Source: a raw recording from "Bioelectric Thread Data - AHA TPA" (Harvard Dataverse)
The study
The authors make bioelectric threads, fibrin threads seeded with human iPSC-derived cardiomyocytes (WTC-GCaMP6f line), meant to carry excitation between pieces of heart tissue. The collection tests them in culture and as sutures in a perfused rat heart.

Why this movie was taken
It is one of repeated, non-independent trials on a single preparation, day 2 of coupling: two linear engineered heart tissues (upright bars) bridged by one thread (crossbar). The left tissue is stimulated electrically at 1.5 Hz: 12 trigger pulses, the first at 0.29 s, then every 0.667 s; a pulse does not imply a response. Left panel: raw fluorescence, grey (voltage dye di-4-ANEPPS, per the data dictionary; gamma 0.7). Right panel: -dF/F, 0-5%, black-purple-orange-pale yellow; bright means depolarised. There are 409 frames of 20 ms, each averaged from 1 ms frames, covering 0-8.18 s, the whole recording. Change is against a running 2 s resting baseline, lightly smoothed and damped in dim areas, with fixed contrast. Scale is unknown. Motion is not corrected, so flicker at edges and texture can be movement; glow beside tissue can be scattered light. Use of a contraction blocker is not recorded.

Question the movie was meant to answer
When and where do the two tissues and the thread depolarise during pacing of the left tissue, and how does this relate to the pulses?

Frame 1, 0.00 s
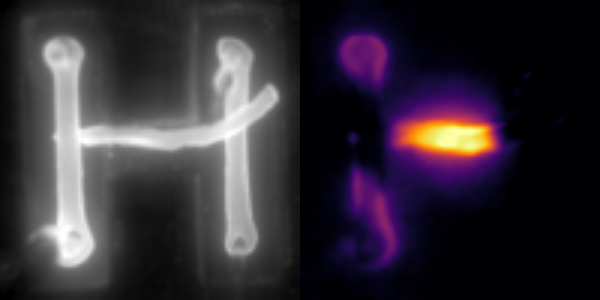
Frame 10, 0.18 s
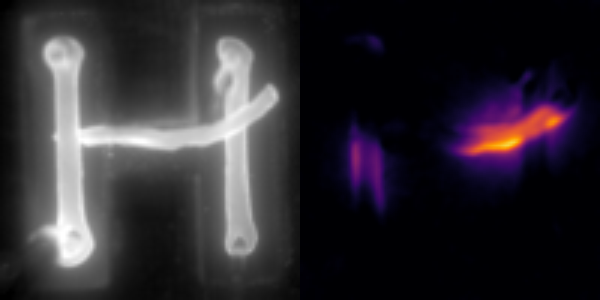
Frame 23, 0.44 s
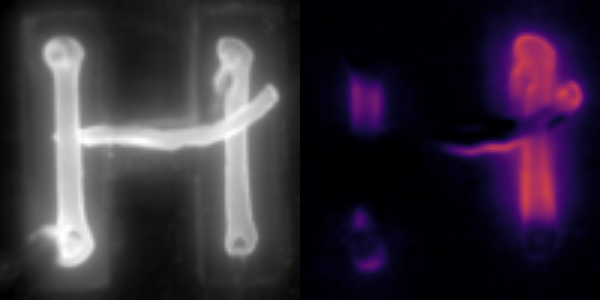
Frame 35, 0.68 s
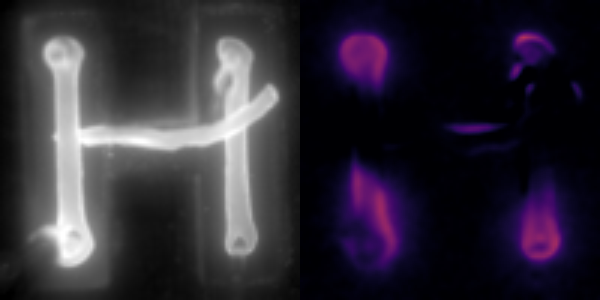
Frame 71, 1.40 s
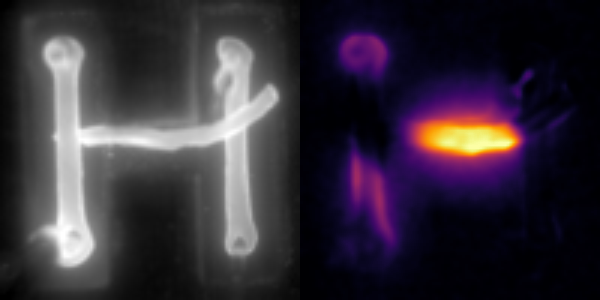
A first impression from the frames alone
The contact that should be easy fails, and the one that should be hard never does. Seen: the thin thread captures the much larger right tissue on all six beats after about 0.1 s. The large left tissue excites the thin thread on only five of eleven recorded waves, after 0.20-0.24 s. Known: source-sink reasoning predicts easier passage from large to small than from small to large. Inference: load mismatch alone does not explain the weak link. Contact quality, gap-junction number, how the thread meets each tissue, or the left tissue's weaker, faster beats may dominate. Rate is a confounder because the left contact is tested every 0.67 s and the right every 1.35 s, yet wave eleven failed after the longer rest.

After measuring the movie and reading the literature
Heart-thread junctions drop beats after short rests
At fast pacing the lab-grown thread picks up only every second beat from the left heart tissue, but this junction passes every beat seen at slow rates and the other junction also drops beats when driven fast, so short recovery time explains the losses better than one good and one bad contact.

What could not be tested comes first: no file challenges the right contact thread-to-tissue faster than 1.07 s, so the asked-for comparison of both contacts in both directions at one rate is incomplete. Everything below is one preparation with dependent beats.

The reader's counts hold. In 044 the left tissue is excited every 0.67 s, the thread fires on 5 of 11 waves, and each thread wave captures the right tissue, 6 of 6. The thread count is unchanged in 108 of 108 analysis settings, and two sister trials give 6 of 11 each. Raw intensity and colour panel agree, and 20 ms averaging could blur delays but not delete a 5% signal. 'Much larger tissue' is not shown: thread 7-11 pixels wide, tissues 8-10, in projection.

The contrast between a failing and a never-failing contact does not survive the other movies. Unpaced, the left contact passes 8 of 8 in the same direction, its delay growing from 0.05-0.08 s to 0.15-0.17 s as intervals shorten to about 1 s. Driven from the other side at 1.5 Hz (056), the formerly right contact drops 2 of 12 waves with growing delay before each loss, as in Wenckebach block. In 044 it looked perfect while being tested only every 1.35 s.

Recovery time sorts nearly everything. Tissue-to-thread, left-contact waves fail 15 of 15 at 0.37-0.44 s after the last thread firing and pass 14 of 15 at 1.06-1.11 s; at the right contact failures come at 0.41 and 0.45 s and passes at 0.47 s or more. One limit near 0.45 s fits both contacts. The exception supports part of the reader's reasoning: wave eleven fails after 1.06 s, at the end of a creep in delay from 0.24 to 0.28 s. Delays after about 1.1 s rest also exceed unpaced ones at similar intervals, so fast beating of the left tissue probably weakens it as a source. Its signal is smaller at 1.5 Hz, but that is not calibrated, and its even smaller signal as follower did not prevent capture.

A direction bias is possible but unproven. The left contact passes thread-to-tissue 6 of 6 at 0.67-0.68 s, against 17 of 33 the other way; the reverse waves may lie just past the recovery limit.

So size mismatch alone is indeed insufficient, but rate is more than a confounder: it is the leading explanation. Junction structure is untested. The record reports only successful propagation. The nearest opened paper shows growing step delay to block at the rabbit AV node; what remains new is the same behaviour at engineered thread contacts.

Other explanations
1. Fixed poor left contact, good right contact (the title's reading). Against: left 8 of 8 unpaced; right drops 2 of 12 in 056. For: the left contact is slower than the right tissue-to-thread (0.23-0.28 versus 0.09-0.26 s, different rest times). As sole cause about 7%; as a contributor quite possible.
2. Direction bias at the left contact. For: 6 of 6 thread-to-tissue at 0.67-0.68 s (056) versus 17 of 33 tissue-to-thread. Against: the left tissue as target had rested roughly 0.43-0.48 s, depending on where the contact is timed, so the reverse waves may sit just on the passing side of the 0.45 s limit; different trials; alternation makes beats dependent; 2:1 and 1:1 may both be stable. About 25%.
3. Thread-entry refractoriness alone. For: the 0.45 s limit. Against: wave 11, and the long delays after 1.1 s rest. About 25% as sole cause of the regular 2:1 pattern.
4. Classical size mismatch alone. Against: losses run opposite to the rule, and widths do not support the assumed size difference. About 5%.
5. Motion, glow or display artefact: about 2%.
6. Stimulus failure: not in 044, where each pulse has a left-tissue wave; it does occur in 052, 5 beats for 8 pulses.
Missing tests: right contact thread-to-tissue faster than 1.07 s, thread pacing, premature single stimuli, histology. None can be run on these files.

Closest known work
Nearest, PMC10154624 (opened, passages): optical mapping of rabbit AV node and Purkinje-ventricular junctions; a step delay between atrium and node grows at fast rates to Wenckebach and block. Same: growing step delay at a junction, then dropped beat. Differs: native heart. Left as new: the same pattern at the contacts of an engineered thread bridging two human tissues.
PMC12477673 (opened, passages): engineered human tissues grafted in rabbit heart couple at 2:1 to 4:1, with one Wenckebach-like case. Differs: acute graft, field effect proposed, no thread.
PMC12740972 (opened, passages): cell-pair review; unequal pairs pass large to small and block small to large. Losses here run the other way, though sizes are not established.
PMC8207359 (opened, passages): simulation, a thin bundle fails to excite a large wall; retrograde conduction not studied.
PMC6004416 (not opened; search abstract): contractile cardiac fibrin microthread; the abstract shown describes contraction.
PMC6864514 (not opened; search abstract): engineered pacemaker tissue and source-sink mismatch.

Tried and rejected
My first version claimed 11 of 11 versus 17 of 33 at one matched interval. Rejected: only 6 of the 11 follow 0.67-0.68 s intervals (the rest 0.72, 0.73, 0.79, 1.13 s and one unknown), and sorting by recovery time weakens a direction effect. 052 as 5 of 5 at the formerly left contact: rejected, because on one wave the upper tissue fires before the contact. Timing tissue on top of the left contact: rejected, thread light overlaps. Ranking delays at left and right contacts in 044: rejected, the right value runs from 0.07 to 0.24 s with the reference point. Falling signal beside the right contact before drops in 056: not used, thread glow overlaps. Beat-wise significance test: not done, beats are dependent. Movie 033: not opened, limit reached.

